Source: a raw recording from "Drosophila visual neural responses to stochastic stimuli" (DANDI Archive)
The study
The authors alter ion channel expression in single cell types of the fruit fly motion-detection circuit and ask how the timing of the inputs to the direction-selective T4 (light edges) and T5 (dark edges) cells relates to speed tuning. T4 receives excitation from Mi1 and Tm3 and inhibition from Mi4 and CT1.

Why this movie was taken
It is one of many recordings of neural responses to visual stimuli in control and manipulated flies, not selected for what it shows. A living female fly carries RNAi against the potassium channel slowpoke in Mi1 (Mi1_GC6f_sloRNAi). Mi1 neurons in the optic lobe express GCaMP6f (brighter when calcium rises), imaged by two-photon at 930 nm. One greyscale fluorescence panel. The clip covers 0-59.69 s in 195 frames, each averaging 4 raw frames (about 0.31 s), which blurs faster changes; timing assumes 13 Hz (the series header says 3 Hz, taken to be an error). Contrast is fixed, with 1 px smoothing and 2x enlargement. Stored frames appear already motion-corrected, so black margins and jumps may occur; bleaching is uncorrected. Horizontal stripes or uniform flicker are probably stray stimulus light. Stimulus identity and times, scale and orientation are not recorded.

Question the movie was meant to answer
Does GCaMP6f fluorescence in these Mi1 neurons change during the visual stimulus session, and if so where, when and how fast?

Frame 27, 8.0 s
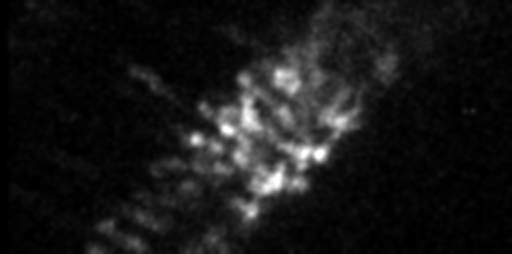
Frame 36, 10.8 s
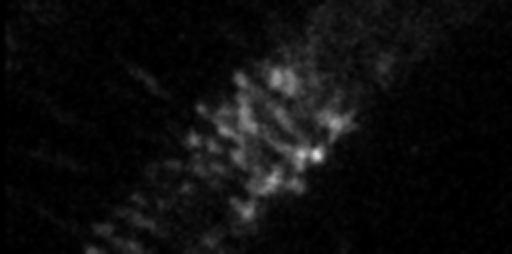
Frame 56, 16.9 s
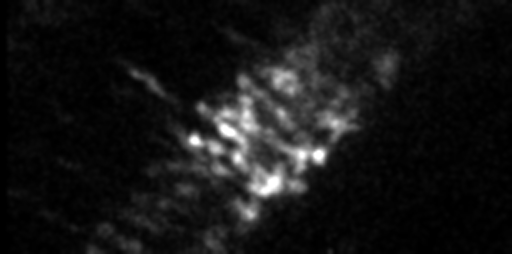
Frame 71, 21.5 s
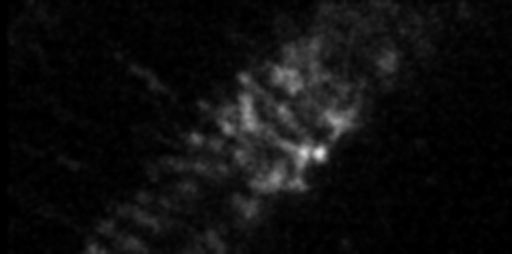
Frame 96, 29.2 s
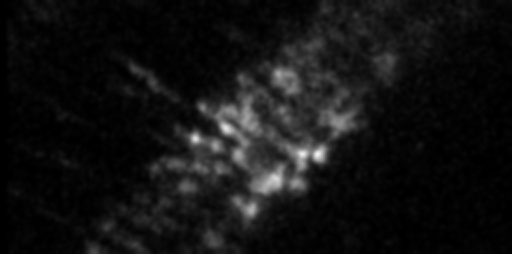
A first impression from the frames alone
Two sets of Mi1 columns swap dominance, and group A usually leads while group B outlasts it within each slow cycle. Frames show a two-way dissociation. Group A is bright with group B dim at 3.4, 4.9, 23.7 and partly 54.5 s. Group B stays up with group A collapsed at 10.8, 21.5, 41.2, 47.7 and 51.4 s. One focus change dimming everything alike would not favour opposite sets at different times. The order also repeats: A at 3.4-6.8 s, both at 8.3 s, B at 10.8 s; A at 16.9 s, B at 21.5 s; A at 30.5 s, both at 32.0 s, B at 33.8 s; A at 50.8 s, B at 51.4 s. Exceptions exist: the upright arbor gained first at 15.1 s, and group B recovered first at 45.8 s. Mi1 cells are columnar, so neighbouring receptive fields seeing a pattern at different times would explain the swaps. Inference: a pattern drifting across visual space, or columns with transient versus sustained kinetics, could give the consistent order. Uneven slowpoke knockdown could slow repolarisation in group B only, which would make kinetics differ between cells of one type.

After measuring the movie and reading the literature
Neighbouring fly vision columns brighten at different times
In one fly, two nearby sets of vision-relay structures brighten together most of the time, but in about a fifth of frames one is clearly brighter than the other relative to its own average, and one often fades slightly later, probably because they view neighbouring parts of the same picture.

Two tests that would settle the cause could not be run: aligning each unit to its own local stimulus, and mapping receptive fields. Neither stimulus nor fields are stored. What follows separates what is seen from what is inferred.

Mi1 neurons are columnar, each serving a small patch of the visual field. Seen: after registration, the A swellings and the marginal cluster move as one unit (r 0.96-0.98), as do the upright arbor and marginal pair of B; between them r is about 0.8. One swelling at (203,107) was misplaced in A and follows the long neurite instead. The swap is genuine in this one movie: requiring three disjoint site pairs to agree, A dominates in 17 of 195 frames and B in 21, 26 of these 38 being still frames. All nine named swap times have the right sign, though 51.4 s is weak and 10.8 and 47.7 s were displaced frames.

The claimed order is weaker. Against it, fast lag is zero, the slow lag of 0.23 s has an interval touching zero and surrogate p=0.13, and directed regressions find nothing. For it, the correlogram is skewed to B later (p=0.009), with the same sign in all thirds. The skew comes from offsets: B falls later in 4/5, 5/7 or 6/7 crossings, by 0.4-0.6 s, whereas onsets differ by less than a frame. 'B outlasts' is fair; 'A leads' is not established.

Cause is inference. Neighbouring columns viewing different parts of a changing picture fits best (about 65%). Equal asymmetries occur in control other5 (8 of 13 pairs; 6 of 10 detrended) and slo other2 (7 of 20), but 0 of 3 in slo other3; two movies could not be tested. Knockdown is therefore not needed. A spatial gradient of lag holds in main and other2 but not in other3 or the control (2 of 4), and both positives are slowpoke flies, which counts against certainty. Intrinsic sustained kinetics in B gain a little from its longer autocorrelation, but filtering A improves prediction of B by under 0.02 and time-reversed filtering does as well.

Frame averaging, clipping and gamma do not create opposite dominance; a short excerpt with about seven slow events could create the lag. Axial motion in a single plane is not fully excluded.

The source paper could not be opened. The nearest opened paper, PMC13211874, already maps Mi1 cells as local spatiotemporal filters with noise bars; what remains is an ordinary descriptive example in one fly.

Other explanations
1. Intrinsic transient (A) versus sustained (B) kinetics, with or without uneven slowpoke knockdown, about 10%. For: B is more autocorrelated (0.75/0.56/0.47 versus 0.64/0.37/0.32), also after surround subtraction; an exponential filter predicts B from A (0.672 to 0.689) but worsens A from B (0.672 to 0.548) at 1 frame time constant; spatial gradients were significant only in slo flies. Against: the gain is tiny, time-reversed filtering does as well (0.709 versus 0.701), long A-above-B epochs (2-7, 53-56 s) lack a later B excess, and a control fly has equal asymmetries. Untested: kinetics aligned to local luminance.
2. Focus or tilt change, about 8%. For: displacements near 24.6, 34.5, 45 and 56 s; motion R2 0.17, just above surrogate 0.16; 10 of 21 B-dominant frames were displaced. Against: 26 of 38 dominant frames were still and still-only asymmetry is larger. Pure axial motion has no direct measure here.
3. Neuropil or out-of-focus mixing smoothing B, about 5%. Against: surround subtraction leaves asymmetry at 0.98.
4. Spontaneous or state-driven activity, about 10%: not testable without stimulus times.
5. For the lag alone, chance or selection: about 35%. Roughly seven slow events, units chosen after viewing, slow-lag p=0.13.

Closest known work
Nearest opened: PMC13211874 (matched passages). Same: Mi1 GCaMP6f two-photon, single-cell spatiotemporal receptive fields from ternary noise bars, and a circuit change (C2 silencing) that delays the Mi1 filter. Differs: no neighbour-pair lag, no slowpoke; filters averaged across cells. What is left as new: only a descriptive, simultaneous comparison of two Mi1 units in one slo fly.
PMC10882054 (matched passages): Tm9 cells vary in receptive field size and temporal response, with heterogeneous wiring. Same: variety within a columnar type. Differs: Tm9, not Mi1; two other Tm types were more stereotyped.
PMC7655108 (matched passages): Mi1 dendrites in M1 and M5; matched passages do not address slowpoke in Mi1.
PMC3466426 (search abstract only): blowfly medulla ensembles, orientation selectivity; different measure.
PMC9474608: source paper, could not be opened.

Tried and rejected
Raw and frame-difference lags: zero. Granger-style regression A to B and B to A: F 0.34 and 0.26. Log A/B against slope of total activity: 0.23, null 0.24. B as exponential low-pass of A: negligible gain. Motion-only and neuropil-only accounts as main cause. Swelling at (203,107) in A. ROI-level gradient p values replaced by unit-level permutation, which dropped other3. First registration attempt failed on a library argument; its replacement recovered a known (3.3, -5.6) shift as (3.2, -5.6), sign reversed by convention.
Could processing have made it? 4-frame averaging (0.31 s) hides faster lags and makes sub-frame onset differences unreadable, but cannot make opposite dominance. Fixed contrast clips B_pair319 in 43 frames and gamma was inverted before measuring; the unclipped arbor agrees. A 60 s excerpt leaves about seven slow events, so the lag could be excerpt-specific. A single optical plane leaves axial motion possible.

